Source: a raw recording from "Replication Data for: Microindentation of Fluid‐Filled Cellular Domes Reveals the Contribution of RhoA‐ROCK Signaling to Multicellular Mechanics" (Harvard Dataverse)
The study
Cultured cell monolayers form domes, places where the sheet lifts off the dish over trapped fluid. The authors indent domes with a micro-tensiometer to study RhoA-ROCK signalling in multicellular mechanics. Cell type and species are not stated; a lab sheet suggests iPSC-derived choroid-plexus-like epithelium (inferred).

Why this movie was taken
It belongs to a permeability assay with 4 kDa dextran, in which nine fields were each recorded twice at '0hr' and twice at '2hr' of Rho activation, with no untreated time-matched control. This is field 9, second '0hr' run, begun 12 min after the first began. It is taken as baseline; whether activator had just been added is not recorded, nor is the time of dextran addition. No stimulus is recorded during the movie. Live top view, one confocal plane, 4x/0.2 NA, 3.04 µm/pixel, field 3.1 mm wide; 4 frames, 78 s apart, 0 to 235 s. Grey is 488 nm-excited fluorescence, inferred to be dextran; darker means less dye in the section. There is no recorded cell label, domes are not annotated and bright specks are unidentified. Contrast is fixed within the movie, with the brightest specks clipped; brightness cannot be compared between movies.

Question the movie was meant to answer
How is dextran distributed across the monolayer at baseline, and does that distribution change over about 4 min?

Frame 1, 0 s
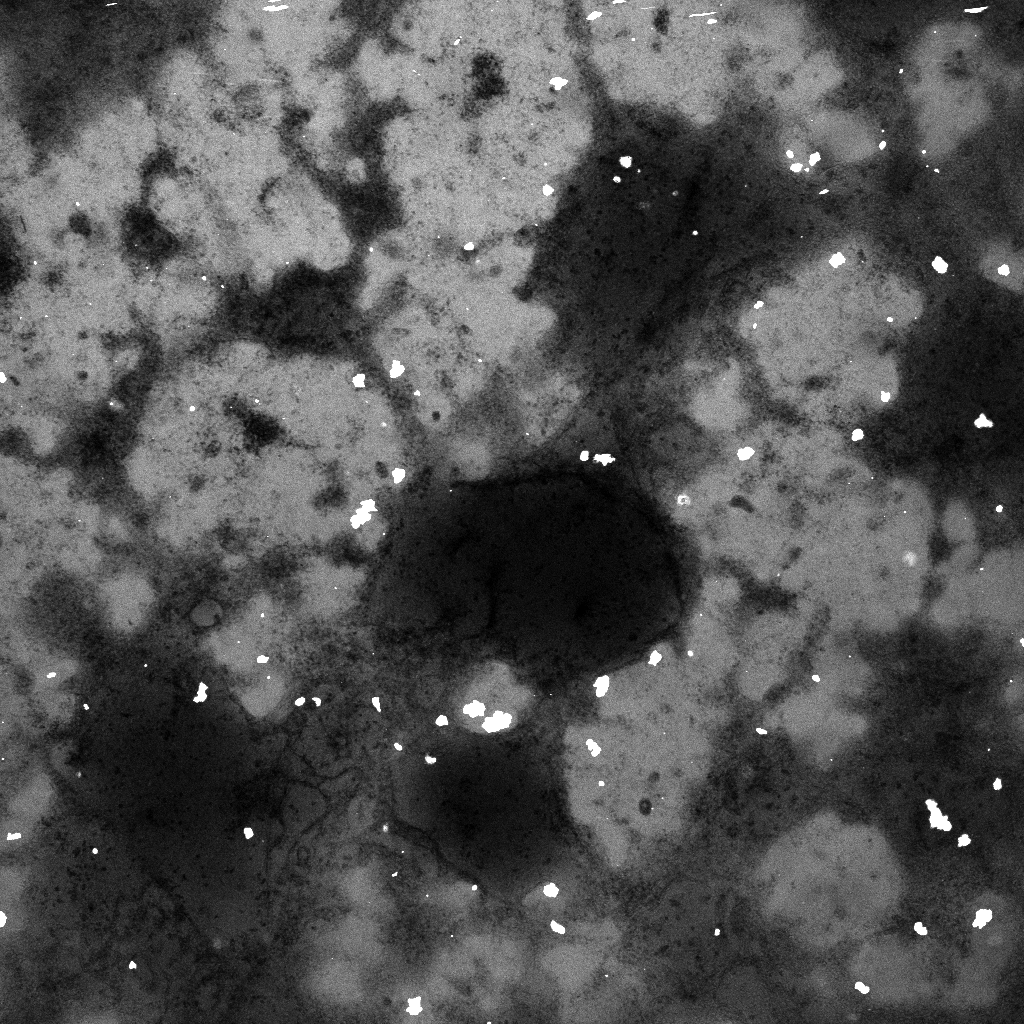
This is probably an epithelial monolayer whose cells pump ions and water from the medium to their basal side. Where that fluid collects faster than it can drain, the sheet lifts off the dish as a dome. In epithelia generally, tight junctions slow the passage of solutes between cells, while RhoA-ROCK drives actomyosin contraction, which sets sheet tension and can loosen junctions. The 4 kDa dextran probes that barrier: it should cross mainly between cells, so dye entering a sealed compartment would report leak. This run is taken as the baseline for Rho activation.

At this moment dextran is very unevenly distributed. Lobed, dye-rich pools, up to several hundred micrometres across, adjoin dye-poor territory. The darkest compartment, near the centre and roughly 0.9 by 0.6 mm, has a sharp, thin, still darker rim along much of its edge, as expected if a cell sheet cut in section encloses fluid that dextran has barely entered. It is my best candidate for an intact dome, though thick tissue or a plane below the dye could also look dark. The pools may be medium above low-lying sheet or fluid beneath it that dye has already reached; one plane cannot separate these. A single frame shows distribution, not permeability.

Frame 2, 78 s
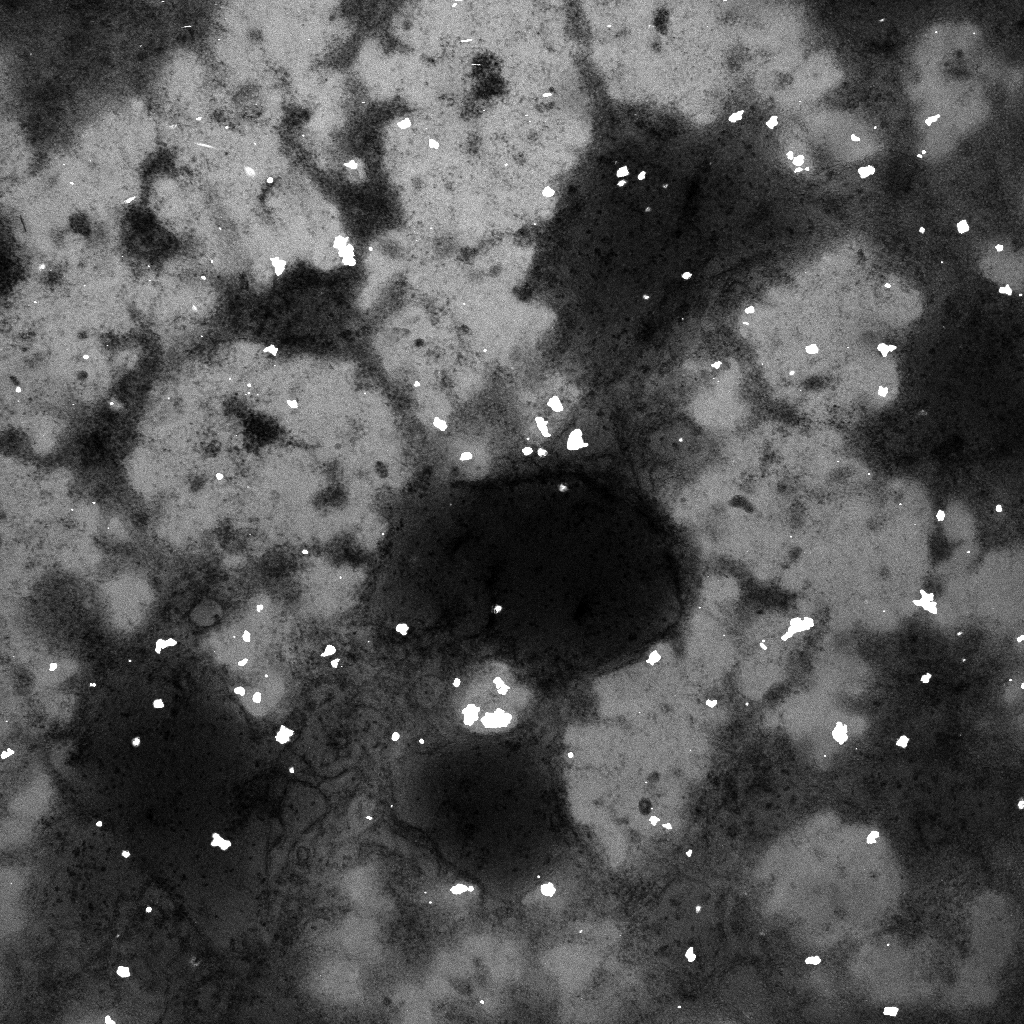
The sheet is keeping its dye-rich and dye-poor compartments apart, with no visible net exchange. Pools and dark territory hold their brightness to within about 1% over 78 s, and the dark central compartment keeps its area to within about 2%. A 4 kDa dextran should diffuse roughly 150 µm through open water in that time (my estimate, from the coefficient quoted in PMC3821608), enough to blur these borders unless something holds them. Their persistence favours a physical barrier, probably cell layers with slow paracellular leak, though solid tissue excluding dye would look as stable. The unchanged outline gives no sign of collapse or rapid swelling. If this is a dome, pumping and drainage may be nearly balanced, or its volume may simply change too slowly to show in 78 s.

Clearly visible specks rise from about 100 to 130 across the field, and only about a fifth of the earlier ones still have a speck in the same place. Most are therefore probably loose particles or aggregates in fluid rather than cells of the sheet. Most of a cluster stays in the small dye-rich pocket below the central compartment, perhaps settled in a valley of medium between raised areas, and a large speck has appeared in another small dye-rich pocket at the base of the dark compartment beneath. Two or three specks now overlie the central compartment, but low axial resolution leaves their depth unclear, so they do not show a breach.

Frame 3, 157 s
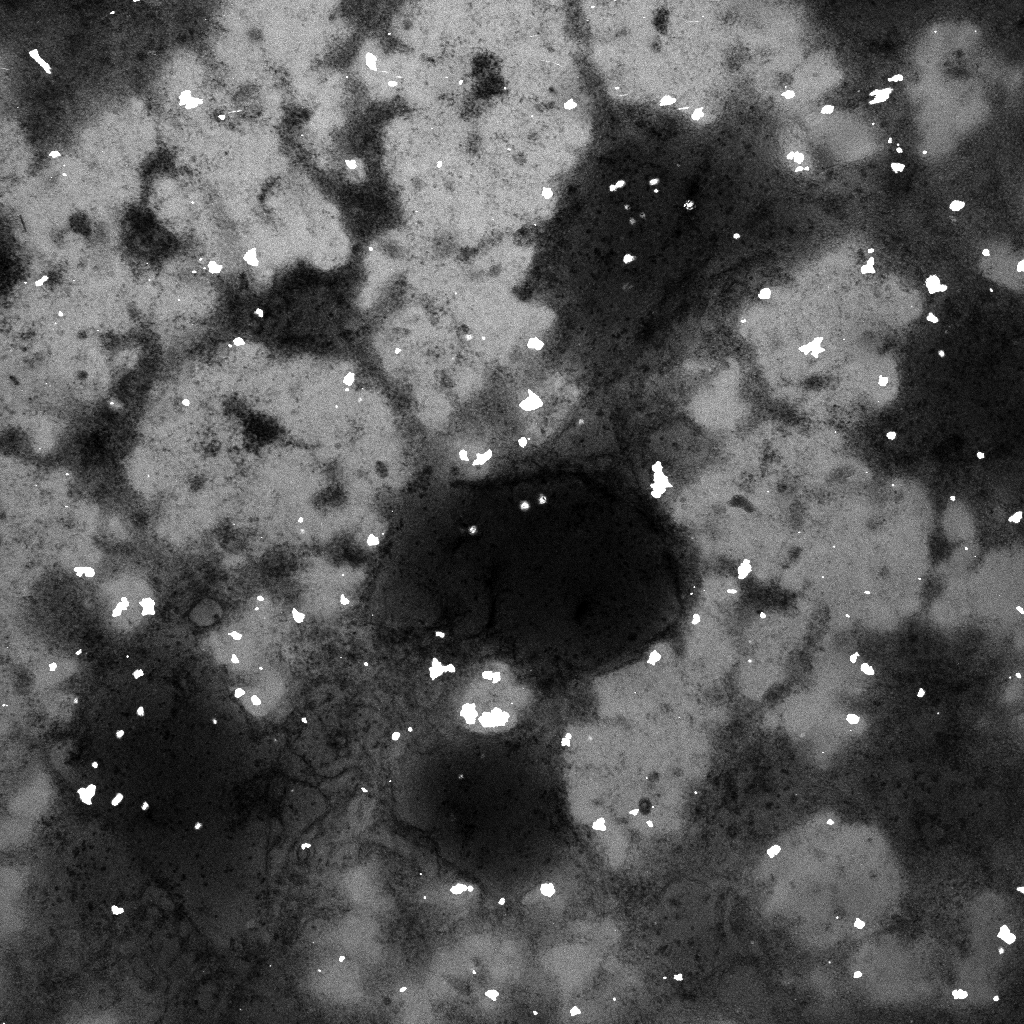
The dextran barrier is still holding. After 157 s, long enough for open diffusion to spread this dye roughly 200 µm (my estimate), the central compartment remains dark to its rim and the neighbouring pools keep their borders. The whole field is about 2% brighter, but dye-rich and dye-poor territory brighten in the same proportion, which is not how dye leaking from one into the other would look. Any leak is too slow to see here, and the unchanged outline again gives no sign of net swelling or drainage. Inside the compartment's lower left, a curved dark line keeps its place and depth; a speck lay across it at 78 s and has gone. It is probably a fixed fold or ridge of the sheet, and it has not moved.

The specks add a clue to relief. They now number about 165 across the field, so more are coming to rest or into the plane. Several over dark areas, including those over the central compartment, are dim-centred or blurred, as if out of focus, so they probably lie in medium above raised sheet. Others have stayed put: the main clumps in the pocket, one speck at the central compartment's lower margin and two along the lower edge of the dark compartment beneath it, one of which was already there at 0 s. Lodging in valleys at dome bases would explain that, though they could simply be stuck to cells.

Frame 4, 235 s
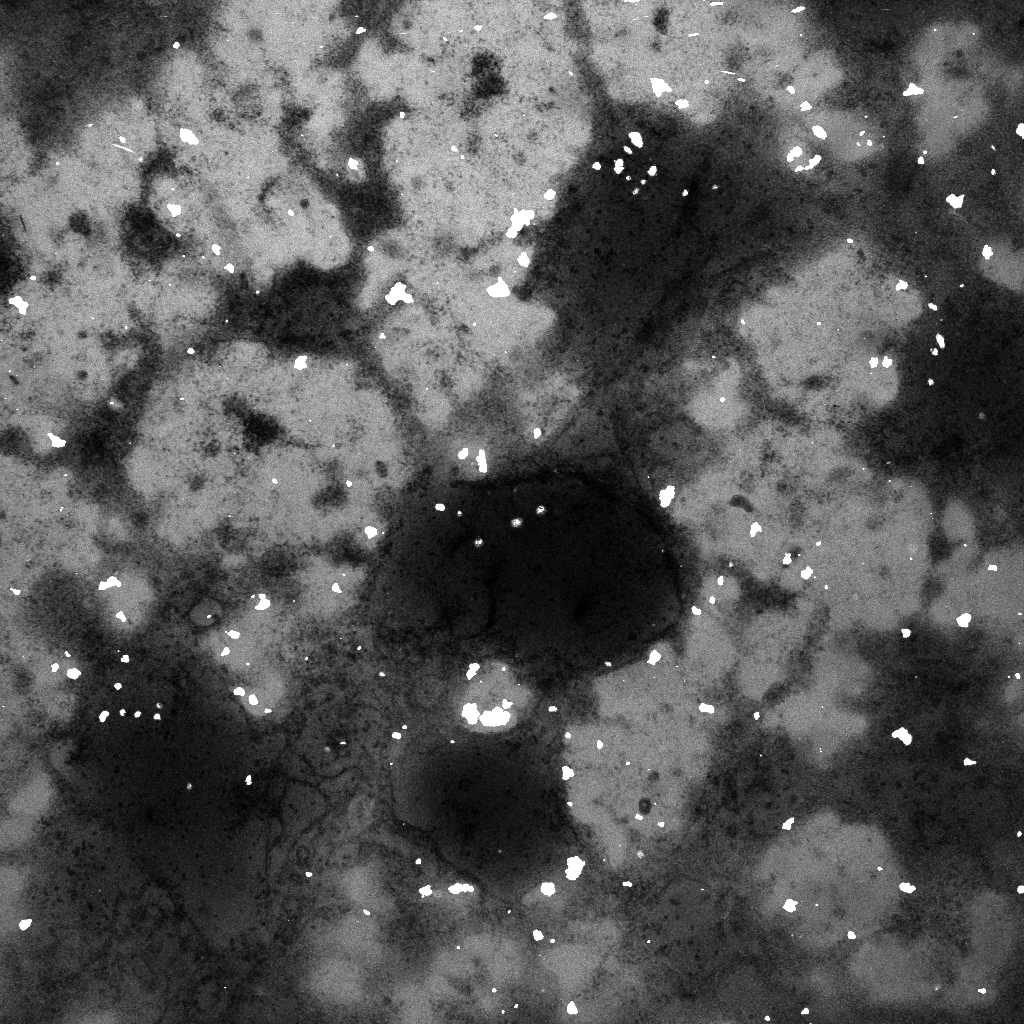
The barrier holds to the end of this run: after 235 s, enough for open diffusion to carry the dextran roughly 250 µm (my estimate), the central compartment is still dark to its thin rim and the dye-rich pools keep their borders. The field is now about 5% brighter than at 0 s, but pools and dark territory have kept their ratio to within about 2%. Leak would raise the dark compartments relative to the pools, so the common rise says nothing about the barrier; a small change in illumination, detection or focus would look like this. The curved line inside the central compartment and the dark streak in the territory above and to its right have kept their places and contrast, so neither shows sheet movement.

The specks are what changes. About 190 are now clearly visible, nearly twice the number at 0 s, over pools and dark territory alike, so particles are probably settling toward the sheet. Three dim-centred specks over the central compartment, if they are the same ones as at 157 s, have shifted together by about 30 to 55 µm, whereas Brownian motion would carry particles over 10 µm across only a few micrometres in 78 s. The medium carrying them is therefore probably flowing gently. Dye borders surviving beside moving fluid strengthen the case for physical separation, by sealed sheet or solid tissue.

At this baseline, then, dextran is patchy and stable over 4 min. That limits any fast leak but cannot exclude slow leak over hours.

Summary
This is probably an epithelium that pumps ions and water beneath itself, lifting domes where fluid collects faster than it drains; in MDCK and other domes, cells pump fluid from apical to basal side (PMC10690596). If these cells are choroid-plexus-like, as inferred, that direction needs explaining, because native choroid plexus secretes toward its apical side. Tight junctions would slow dextran's passage between cells, and RhoA-ROCK contraction could change both sheet tension and junction leak (PMC7278945).

At 0 s dextran was already patchy: dye-rich pools adjoined dye-poor compartments, including a partly rimmed central one about 0.9 by 0.6 mm, the best dome candidate. At 78, 157 and 235 s the borders stayed in place and the central compartment's area held to within about 2%, although open diffusion should have carried this dye roughly 250 µm by the end (my estimate). The field brightened by about 5%, but pools and dark territory kept their ratio to within about 2%, so this was not exchange between them. A physical barrier best explains this, either a sealed sheet or dye-excluding tissue. The steady outlines gave no sign of collapse or rapid swelling; if these are domes, pumping and drainage may be balanced, or 4 min may be too short to see a change. Meanwhile visible specks nearly doubled, from about 100 to 190. Most did not keep their places, so the medium was probably flowing and particles settling, while a minority stayed lodged, some beside dark compartments.

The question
Partly answered. All four frames show dextran distributed unevenly, in lobed pools separated by dye-poor territory. Comparing 0 with 235 s shows no redistribution: the central compartment stays dark to its rim relative to the pools, and the changes that occur are a uniform slight brightening and moving, accumulating specks. Another field dimmed slightly in its matching run, so overall brightness is not a measure of leak. This argues against fast leak over 4 min but cannot exclude slow leak. The movie does not show which pools lie above or below the sheet, whether dark compartments are domes, or how long dextran had been present, so it gives no permeability value. Its baseline status is also assumed. A Rho effect cannot be judged from this run alone, and even the 2 h comparison lacks an untreated time-matched control.

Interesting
1. Specks over the central compartment increase from none at 0 s to two or three at 78 s, three or four at 157 s and five at 235 s, many dim-centred or blurred. The whole field gains specks at the same time, so this is probably general settling rather than something special to a raised sheet. At 0 s a few specks in the first-scanned strip are drawn out sideways, as if still moving while being scanned; stage travel between the nine fields may stir the medium. The increase is clear, the cause a guess. Depth-resolved, faster particle tracking with a still stage would test it.

2. The central compartment has a thin, sharp rim along its upper and right edges but brightens gradually over about 0.3 mm toward its left. The dark compartment beneath it is similarly mixed, with a dark line at its lower left and gradual edges elsewhere. Each could be a lopsided dome with one steep and one shallow wall, or differ in depth relative to the plane. The contrast is clear, the explanation a guess. Z-stacks with a membrane dye would show the profiles.

3. Fine, branching dark lines run through the territory below and left of the central compartment and persist throughout. They may be folds in slack sheet, perhaps from earlier dome collapse, or thicker cell ridges. I am moderately sure they are structural and unsure of their origin. F-actin imaging, plus long recordings through dome collapse, would test this.

